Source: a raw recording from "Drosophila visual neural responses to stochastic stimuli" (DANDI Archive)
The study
The authors image neurons of the motion-detection circuit in the optic lobe of living fruit flies during visual stimulation, and alter ion channel expression in single cell types to ask how the timing of excitatory and inhibitory inputs sets the speed tuning of motion detection.

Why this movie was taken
It is one of many recordings, not chosen for what it shows, made to measure responses of single cell types in control and manipulated flies. This female carries RNAi against the calcium channel cacophony in Tm3, an excitatory medulla input to the T4 motion detectors. Tm3 neurons express the voltage indicator ArcLight, which dims slightly on depolarisation. One panel shows two-photon fluorescence (930 nm excitation) in grey. The clip is an excerpt (raw frames 4257-5036 of 8498), 4 raw frames averaged per frame: 195 frames, 0 to 59.69 s, about 0.31 s apart, if the stated 13 Hz is right (a series header says 3 Hz). Frames appear already motion-corrected, which can leave black margins or jumps; 1 px smoothing, fixed contrast, no bleaching correction. Stimulus and its timing in this clip are not stored; stripes or uniform flicker are probably stray stimulus light. Voltage signals may be too small to see. Scale and orientation unknown.

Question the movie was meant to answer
Does ArcLight fluorescence in these Tm3 neurons change during the session, and if so, when and where?

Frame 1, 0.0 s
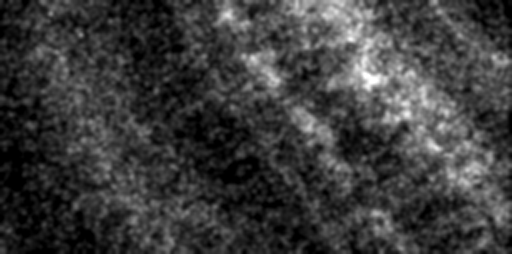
Tm3 neurons are columnar cells of the fly's optic lobe, repeated across the medulla so that neighbouring cells sample neighbouring points in visual space. From other work, each sends a neurite through the medulla into the lobula, branching in particular layers. Light increments reach it largely through L1, whose glutamatergic input is inhibitory: brightening hyperpolarises L1, relieves that inhibition and depolarises Tm3. Tm3 then releases acetylcholine onto T4 dendrites in medulla layer M10, where excitation and inhibition of different timing create direction selectivity.

Cacophony carries the presynaptic calcium current that triggers release, and may also shape the voltage response. Knocking it down in Tm3 tests whether the cell's own electrical kinetics change. ArcLight reports membrane voltage, so an ON depolarisation should appear as slight dimming, and hyperpolarisation as brightening.

Here the ArcLight-labelled membrane lies in roughly parallel strata: a broad, strong band, a thinner, patchy one beside it, and a fainter, diffuse zone farther away. These are probably layered arbors of many Tm3 cells, with the patches perhaps marking columns, though I can't assign specific layers. Single cells are not resolved. Brightness reflects membrane density and expression as well as voltage, so this frame gives a baseline, not an activity state.

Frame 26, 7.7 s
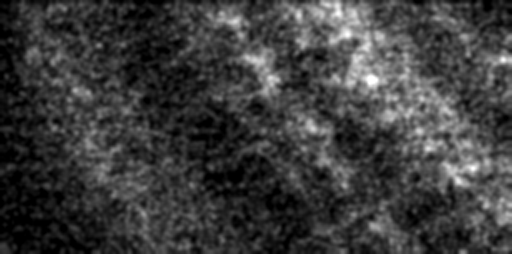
Tm3 neurons probably depolarise together near 5 s. ArcLight dims in all three strata between 4.6 and 5.5 s, by about 9% in the broad stratum, 12% in its patchy neighbour and 6% in the diffuse zone, and it does so along the whole visible stretch of the broad stratum at once. Much of this reverses within a second, but the broad and patchy strata then stay 4 to 5% below their earlier level, while the diffuse zone returns most of the way. That resembles an early peak followed by a smaller maintained depolarisation.

ArcLight in cultured cells loses 30 to 40% for 100 mV [PMC4242678], so dimming of this size is plausible for a graded response. A light increment would produce it, although the stimulus is not stored. Tissue movement is unlikely, because no sideways shift coincides with it; one event alone cannot exclude a dip in laser power.

The small points that come and go within the strata are photon noise. The patches of the thinner stratum stay in place, so they are probably local concentrations of labelled membrane, consistent with column-like arbors. The effect of cacophony knockdown cannot be judged here.

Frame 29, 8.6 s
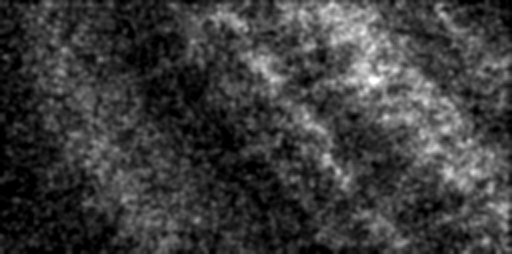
Tm3 voltage shows no resolvable change over this further second. The broad stratum neither dims nor brightens as a whole, and the bright clumps along its far stretch change outline from frame to frame without spreading in any direction, so they do not trace a depolarisation passing between columns.

One compact bright spot in the broad stratum does persist through the interval, unlike the flickering points noted earlier. It is probably a dense piece of labelled membrane, such as a varicosity or a bundle of neurites, rather than a hyperpolarised site, since steady brightness cannot separate membrane amount from voltage. The thinner stratum looks more continuous between its patches at 8.6 s, which could be photon noise or a slight shift of the tissue through the focal plane. Its patches may therefore be joined by fainter arbor rather than being fully separate columns.

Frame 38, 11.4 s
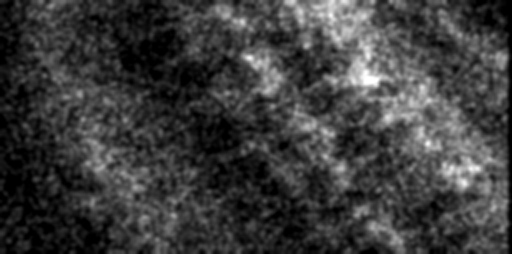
The Tm3 membrane probably becomes slightly more hyperpolarised at about 9.8 s. The broad stratum is 3 to 4% brighter from 9.8 to 11.4 s than over the second before, and the other two strata rise by only about 1%, close to their noise. The change is small, but if the dimming near 5 s was a response to light, this could be the cells repolarising as that light ended, roughly five seconds later.

The compact spot in the broad stratum stays in place throughout, supporting its reading as dense membrane. A faint arm reaches from it toward the thinner stratum in several frames, including 9.8, 10.5 and 11.4 s, and is possibly a neurite linking two arbor layers of a Tm3 cell.

Farther along the broad stratum, a clump is conspicuous at 9.2 s, weaker in between and bright again at 11.4 s at about the same site. Its last brightening could in principle be local hyperpolarisation, but a region this small fluctuates by about 5% from frame to frame, and a black margin at 11.1 and 11.4 s shows that the tissue had shifted sideways. One bright frame is not a response.

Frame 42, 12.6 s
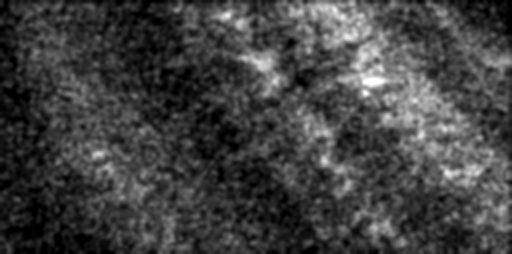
Tm3 membrane probably hyperpolarises together at about 12.3 s. After a slightly dim pair of frames at 11.7 and 12.0 s, ArcLight rises between one frame and the next, and by 12.3 to 12.6 s it is about 7% higher in the broad stratum, 10% higher in the patchy one and 5% higher in the diffuse zone. A light decrement, or the end of a light increment, would raise ArcLight this way by letting L1 inhibit Tm3 again, although the stimulus is not stored.

The black margin disappears at 12.3 s, so tissue movement has to be considered. A focal shift, however, should not brighten three separate layers by similar fractions, so a shared voltage change is likelier.

The compact spot, softer at 11.7 and 12.0 s and bright at 12.3 and 12.6 s, follows the strata around it, as does the patch of the thinner stratum that weakens and recovers. The clump farther along is present in all five frames and changes mainly in outline, so it is probably a standing concentration of labelled arbor, perhaps several Tm3 branches packed together. Nothing travels between columns, and the effect of losing cacophony remains untested here.

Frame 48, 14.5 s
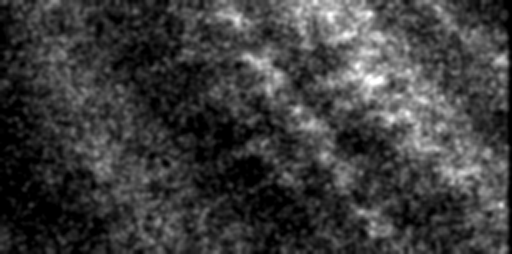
The Tm3 arbors reach a shared brightness peak and then return, so the hyperpolarised phase that began at about 12.3 s is probably ending. From 12.9 to 13.5 s the broad, patchy and diffuse strata are all 7 to 8% above their average. By 13.8 to 14.5 s the broad and patchy strata are only about 3% above it and the diffuse zone has reached its average. Because three separate layers rise and fall together, a voltage change common to these cells explains the sequence better than movement or photon noise.

Fine detail is less informative. The compact spot in the broad stratum blurs into its surroundings at 14.2 s while the clump farther along stays bright; at 14.5 s the spot is distinct again and the clump is fainter. These opposite swings are confined to small regions and last one frame, as expected from few detected photons. The spot softened with no black margin at 14.2 s and sharpened with one at 14.5 s, so sideways movement does not govern it.

The clump keeps its site while its outline changes, which fits several packed branches. The thinner stratum's patches form a nearly continuous chain at 14.5 s, supporting fainter Tm3 arbor between them rather than isolated columns.

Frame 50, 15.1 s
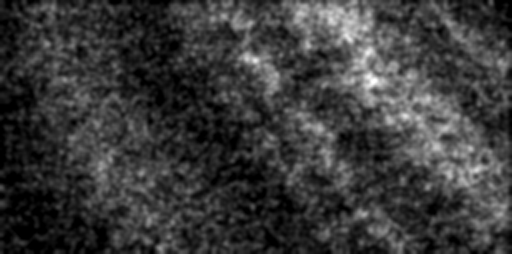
Tm3 neurons probably depolarise together again, ten seconds after the first shared dimming. Within 0.6 s ArcLight falls by about 10% in the broad stratum, which is already dimmer at 14.8 s, and by a similar amount in the patchy one, which is still bright at 14.8 s and drops by 15.1 s. The diffuse zone had already fallen to slightly below its average by 14.5 s and does not drop further. A light increment relieving L1 inhibition would have this effect and this speed, and the repeated size makes a chance fluctuation unlikely, though the stimulus is not stored.

The fainter, more broken chain of patches at 15.1 s is therefore more likely part of this loss of ArcLight brightness than a change of focus, and it does not count against arbor joining the patches. The compact spot and the clump stay at their sites, as dense membrane would, while the tissue around them dims.

A thin, faint strand beyond the broad stratum, on the side away from the patchy one, is clearest at 15.1 s. It was already partly visible at 14.5 s, so it is probably a standing neurite or arbor edge, not a new signal.

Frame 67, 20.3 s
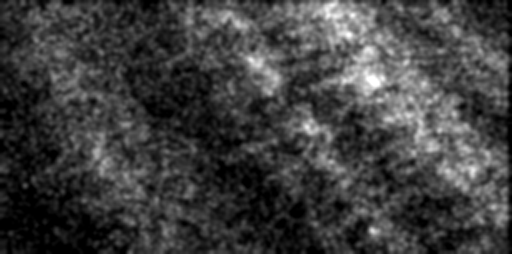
Tm3 membrane recovers only partly from its depolarisation and then brightens sharply near 20 s. From 15.7 to 19.1 s the broad stratum remains about 2% below its average and the patchy one about 1% below, while the diffuse zone is already back. The strata dim again briefly at 19.4 and 19.7 s, then all rise by about 7% by 20.0 to 20.3 s. This looks like a peak of depolarisation, a weaker maintained one, and repolarisation about five seconds after onset. Light switching on and off would fit, but the stimulus is not stored.

At 19.4 s the compact spot in the broad stratum looks bright although the strata around it are dim. A region this small fluctuates by several percent from frame to frame, so the larger areas are the better guide to voltage.

The arm reaching from the compact spot toward the patchy stratum is present through these five seconds, and fainter parallel processes cross the same gap. They are probably neurites linking the arbor layers of neighbouring Tm3 cells. The strand beyond the broad stratum also persists, as fixed membrane would. The dark pocket between the strata is probably neuropil where Tm3 branches little, because ArcLight dims only slightly on depolarisation.

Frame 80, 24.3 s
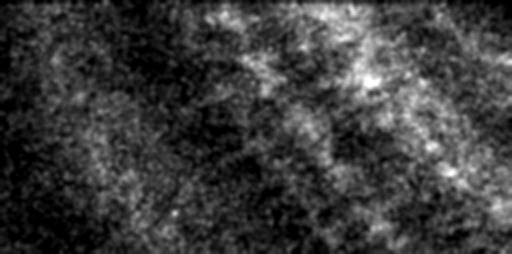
Tm3 membrane stays in its brighter, probably more hyperpolarised state for most of these four seconds. All three strata hold about 4% above their average from 20.6 to 24.0 s; by 24.3 s the broad stratum has slipped to about 2% above, the patchy one to its average and the diffuse zone to slightly below. The plateau is shared by separate layers, and no brightening passes between columns, as expected if these cells receive a common input such as a change in overall light.

The compact spot in the broad stratum is weaker at 22.2 s and strong again at 23.7 s without the strata following, so this local flicker is noise rather than voltage.

The arrangement of membrane is fixed. A small punctum between the compact spot and the farther clump is bright at 22.2 and 24.3 s at nearly the same site, so it is probably another dense piece of Tm3 arbor, such as a varicosity. The clump itself keeps its place as its outline changes. The patchy stratum forms a nearly continuous chain at 23.1 s and is more broken at 24.3 s, a second sighting that makes fainter Tm3 arbor between the patches more likely.

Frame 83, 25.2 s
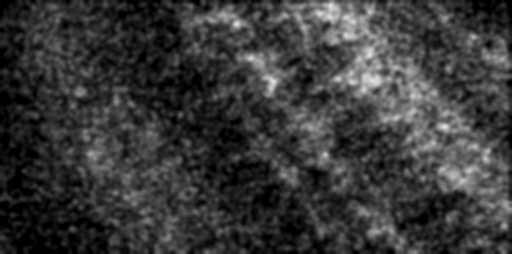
Tm3 neurons probably depolarise together for a third time, again ten seconds after the last. Between 24.9 and 25.2 s ArcLight drops in all three strata, reaching about 10% below the preceding second and a half in the broad and patchy strata and 7% in the diffuse zone. The compact spot, the punctum and the clump fade with the arbor around them, so their softening belongs to the shared change. The regular ten-second interval suggests an externally timed cause, most likely a repeated light increment, although the stimulus is not stored.

Tissue movement is a weaker explanation: a black margin at 24.6 s is gone by 24.9 s, before the drop, when the patchy stratum is still at its brightest of this second. Photon noise would not be shared across separate layers.

The arm from the compact spot toward the patchy stratum is unusually clear at 24.9 s, just as that stratum forms a continuous chain. Both support standing neurites and joined arbor that become easier to see when ArcLight is brighter. The punctum's loss at 25.2 s accompanies the shared dimming, so it does not argue against a varicosity.

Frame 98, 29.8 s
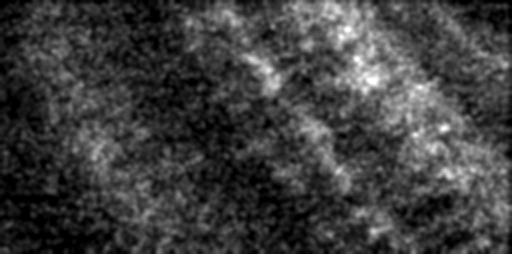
Tm3 membrane recovers slowly from the depolarisation at 25.2 s, and the layers differ in how fast. The diffuse zone is within about 1% of its average from 26.2 s on, while the broad and patchy strata still lie 5% below theirs until 27.4 s and about 2% below until 29.5 s. At 29.8 s all three are brighter than average. An early peak and a longer maintained phase would produce this course, and the maintained part seems stronger in the broad and patchy arbors. Such unequal recovery is hard to explain by a dip in laser power, which should affect every layer alike.

The compact spot regains a sharp core by 25.8 s while still dim overall, and it fluctuates after that, as expected in a small region.

The punctum between the spot and the clump returns at nearly the same site at 26.8, 28.3 and 28.9 s, which supports the varicosity reading. A second point close by is distinct at 25.2, 26.8 and 29.8 s, so this part of the stratum probably holds several dense pieces of Tm3 arbor.

The strand beyond the broad stratum is long and clear at 29.8 s, as a standing neurite would be, and the patchy stratum again forms a nearly continuous chain.

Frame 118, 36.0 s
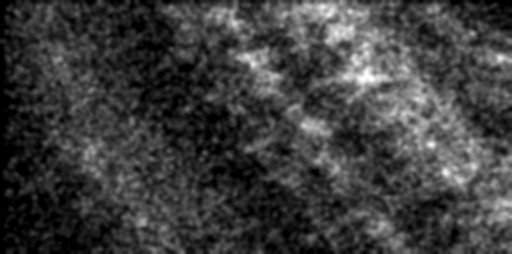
Tm3 membrane passes through another bright, probably hyperpolarised phase, but the depolarisation due near 35 s is missing or too small to resolve. The broad stratum and diffuse zone average 4 to 5% above their usual level from 30.8 to 32.9 s, with a peak at 32.0 s, and then decline gradually. At 35.1 s the strata fall by only 1 to 2%, within noise, where shared drops of 6 to 12% began at about 5, 15 and 25 s. The stimulus may have differed on this cycle, or the cells may have responded less; the movie cannot tell which.

The widest black margin so far, from 33.8 to 36.0 s, shows a sideways shift larger than at any earlier dimming, yet no abrupt brightness change accompanies it. That makes movement a poor explanation for those drops. The diffuse zone is slightly faint at 35.1 and 36.0 s, partly because it is falling from its peak at 32.0 s.

A punctum between the compact spot and the clump is distinct at 30.8 s and through most later frames, which favours a dense piece of Tm3 arbor. The arm toward the patchy stratum recurs, as a standing neurite would, and a bright point near the far end of the outer strand is probably a local swelling or a process cut in cross-section.

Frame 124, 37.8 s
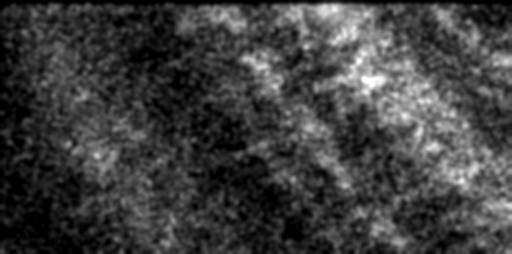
Tm3 membrane shows at most a slight further hyperpolarisation over these 1.8 seconds. The broad stratum is about 2 to 3% brighter from 36.3 to 37.5 s than over the second before, and brighter still in the single frame at 37.8 s, but the patchy stratum and diffuse zone hardly follow. Without agreement between layers I would not call this a firm response, and no brightening or dimming passes between columns.

The compact spot in the broad stratum stays bright in all seven frames while its outline changes, sometimes with a fainter second lobe beside it (36.3 and 37.2 s). It may be two or more closely packed pieces of Tm3 membrane that are only partly resolved, though photon noise could also split it.

The punctum is lost at 36.6 s, bright at 36.9 s, weak at 37.2 s and bright again at 37.5 s, without matching changes in the spot. This flicker fits photon noise better than voltage.

The strand beyond the broad stratum runs almost to its bright far point at 36.3 s, so that point is more likely a swelling on the same process than a separate neurite. The diffuse zone again has a distinct brighter patch at 37.8 s, which argues against steady bleaching as the cause of its faintness at 36.0 s.

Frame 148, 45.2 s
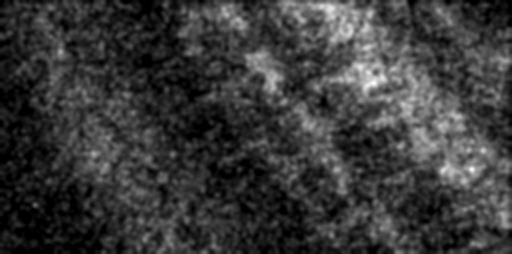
Tm3 neurons stay in a bright, probably hyperpolarised state for about six seconds and then appear to depolarise together at 45.2 s. The broad stratum holds 4 to 5% above its average from 37.8 to 43.7 s, the patchy stratum 2 to 3% above, and both slip slightly by 44.9 s. Within the next frame ArcLight falls in all layers, ending about 10% below the preceding second and a half in the broad and patchy strata and 7% in the diffuse zone. The drop comes twenty seconds after the one at 25.2 s, so the ten-second rhythm continues despite the weak or absent response near 35 s. A repeated light increment is the likeliest cause, but the stimulus is not stored.

The softer compact spot and indistinct punctum at 45.2 s therefore belong to this shared dimming, rather than to a change of focus.

The clump has a similar V-shaped outline at 37.8, 39.1 and 40.3 s, loses it at 41.5 s, and partly regains it by 45.2 s. Its outline may come from a few fixed Tm3 branches meeting or lying close together.

A thin, faint strand beside the patchy stratum, on the side toward the diffuse zone, is visible at 40.3 and 41.5 s and persists when these seconds are averaged, so it is probably a fine neurite.

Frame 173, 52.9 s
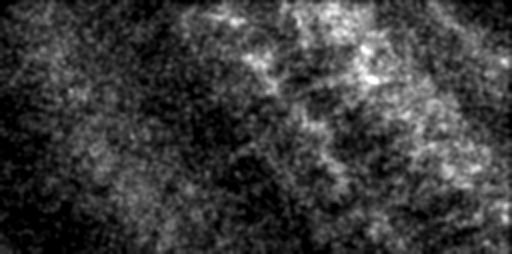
Tm3 membrane stays dim for about four seconds after the drop at 45.2 s and then returns to its average. The strata remain 3 to 4% low from 45.8 to 49.2 s, after the deepest two frames, and by 49.5 s they are back within about 1%. An early peak and a smaller maintained depolarisation, ending four to five seconds after onset, would look like this and match the earlier cycles. This time the diffuse zone recovers about as slowly as the others, so its quicker return in earlier cycles is not constant. The bright phase that followed before is absent: the strata only hold their average up to 52.9 s.

The compact spot is bright at 46.5 s, diffuse at 47.7 s and sharp again at 50.5 and 52.9 s. Its slow part follows the strata, and its frame-to-frame part is noise.

A second bright area beside the spot, along the stratum, appears at 49.2 and 51.7 s and is a distinct point at 52.9 s. This supports at least two dense pieces of Tm3 membrane there. At 52.9 s the arm from the spot reaches most of the way to the patchy stratum, as a neurite crossing the gap would, though I can't tell whether it belongs to one cell. The outer strand and its bright far point also recur.

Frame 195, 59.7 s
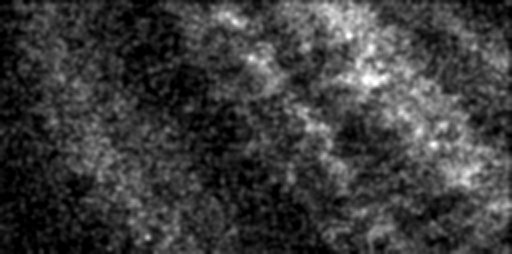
Tm3 neurons probably depolarise together once more at 55.4 s, ten seconds after the previous drop. ArcLight falls by 7 to 8% in all three strata between 55.1 and 55.4 s, stays low for a second frame and is nearly back to its level by 56.6 s. This response is shorter than the earlier ones and leaves little maintained dimming. From 56.9 s the strata stay near their average, apart from one bright frame at 58.2 s.

The compact spot broadens at 56.3 s and regains a sharper core by 57.5 s. A punctum between spot and clump recurs at nearly the same site at 55.1, 56.3, 57.5 and 59.7 s, as dense Tm3 membrane would. The arm toward the patchy stratum is clear at 54.2 s and mostly a short stub by 59.7 s, but averaging these seconds shows it crossing much of the gap beside thinner parallel processes, as neurites linking the layers would.

Across the minute, Tm3 membrane keeps a fixed arrangement while its brightness changes together in a rough ten-second rhythm. A repeated visual stimulus is the likeliest driver. Confirming that needs the stimulus record, and judging the effect of cacophony knockdown needs control flies under the same stimulus.

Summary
Tm3 neurons carry light-increment signals through the medulla to T4 motion detectors. From other work, brightening relieves inhibition from L1, Tm3 depolarises, and its acetylcholine release excites T4. Cacophony carries the presynaptic calcium current for that release; here it is targeted by RNAi, and ArcLight should dim when Tm3 depolarises.

Over 59.7 s, the labelled Tm3 membrane kept one arrangement: a broad dense stratum, a thinner patchy one and a diffuse zone farther away, probably arbors in different layers joined by thin neurites. Its ArcLight brightness changed together in a rough ten-second rhythm. All strata dimmed abruptly, by 6 to 12%, at about 5, 15, 25, 45 and 55 s, usually kept a smaller dimming for several seconds, and returned or brightened near 10, 12, 20, 30 and 49.5 s. No clear drop came at 35 s. These are probably shared depolarisations and repolarisations driven by a repeated visual stimulus. Frame-to-frame flicker of the spot, punctum and clump is mostly photon noise.

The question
Yes, in this excerpt. When: drops at 4.9–5.5, 14.8–15.1, 25.2, 45.2 and 55.4 s, the last three completed within one 0.31 s frame, with bright phases peaking near 13 and 32 s and held at 20–24 and 38–44 s. Where: every stratum, along the whole visible stretch of the broad one, with larger losses where labelled membrane is denser. Nothing travelled between columns. The changes do not follow image shifts, and a large shift at 34–36 s caused no drop. Stray light would add signal, and a laser dip should affect layers alike, yet the diffuse zone often recovered first; laser power was not recorded, so this is not proof. Net bleaching is negligible: bright membrane ends within 1% of where it began. Dips of about 2% lasting two frames could be missed. The excerpt covers about 9% of the recording. Another knockdown fly shows a ten-second rhythm too, and two control clips show none this strong, but stimulus and arbor region may differ, so the effect of cacophony knockdown is untested.

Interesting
1. The dimming often has an early peak and a maintained phase that is weaker in the diffuse zone (15–19, 25–29 s), though not at 45–49 s. Arbor layers of Tm3 may differ in how long they stay depolarised. Confidence is high for shared dimming, moderate for a voltage cause and low for the layer difference. Many stimulus-aligned cycles with layer markers would test it.

2. The cycle near 35 s gave no clear drop, and the response at 55 s ended within about a second. Stimulus contrast may vary, or Tm3 may respond variably. Confidence is high for the difference and low for its cause; the stimulus record would decide.

3. An arm from the compact spot and thinner parallel processes cross the gap between strata when frames are averaged. They are probably neurites linking the layers, one per cell or column. Confidence is high that they are fixed structures and moderate for their identity. Single-cell labelling with a column marker would test this, and a presynaptic marker would show whether the spot and punctum are release sites.

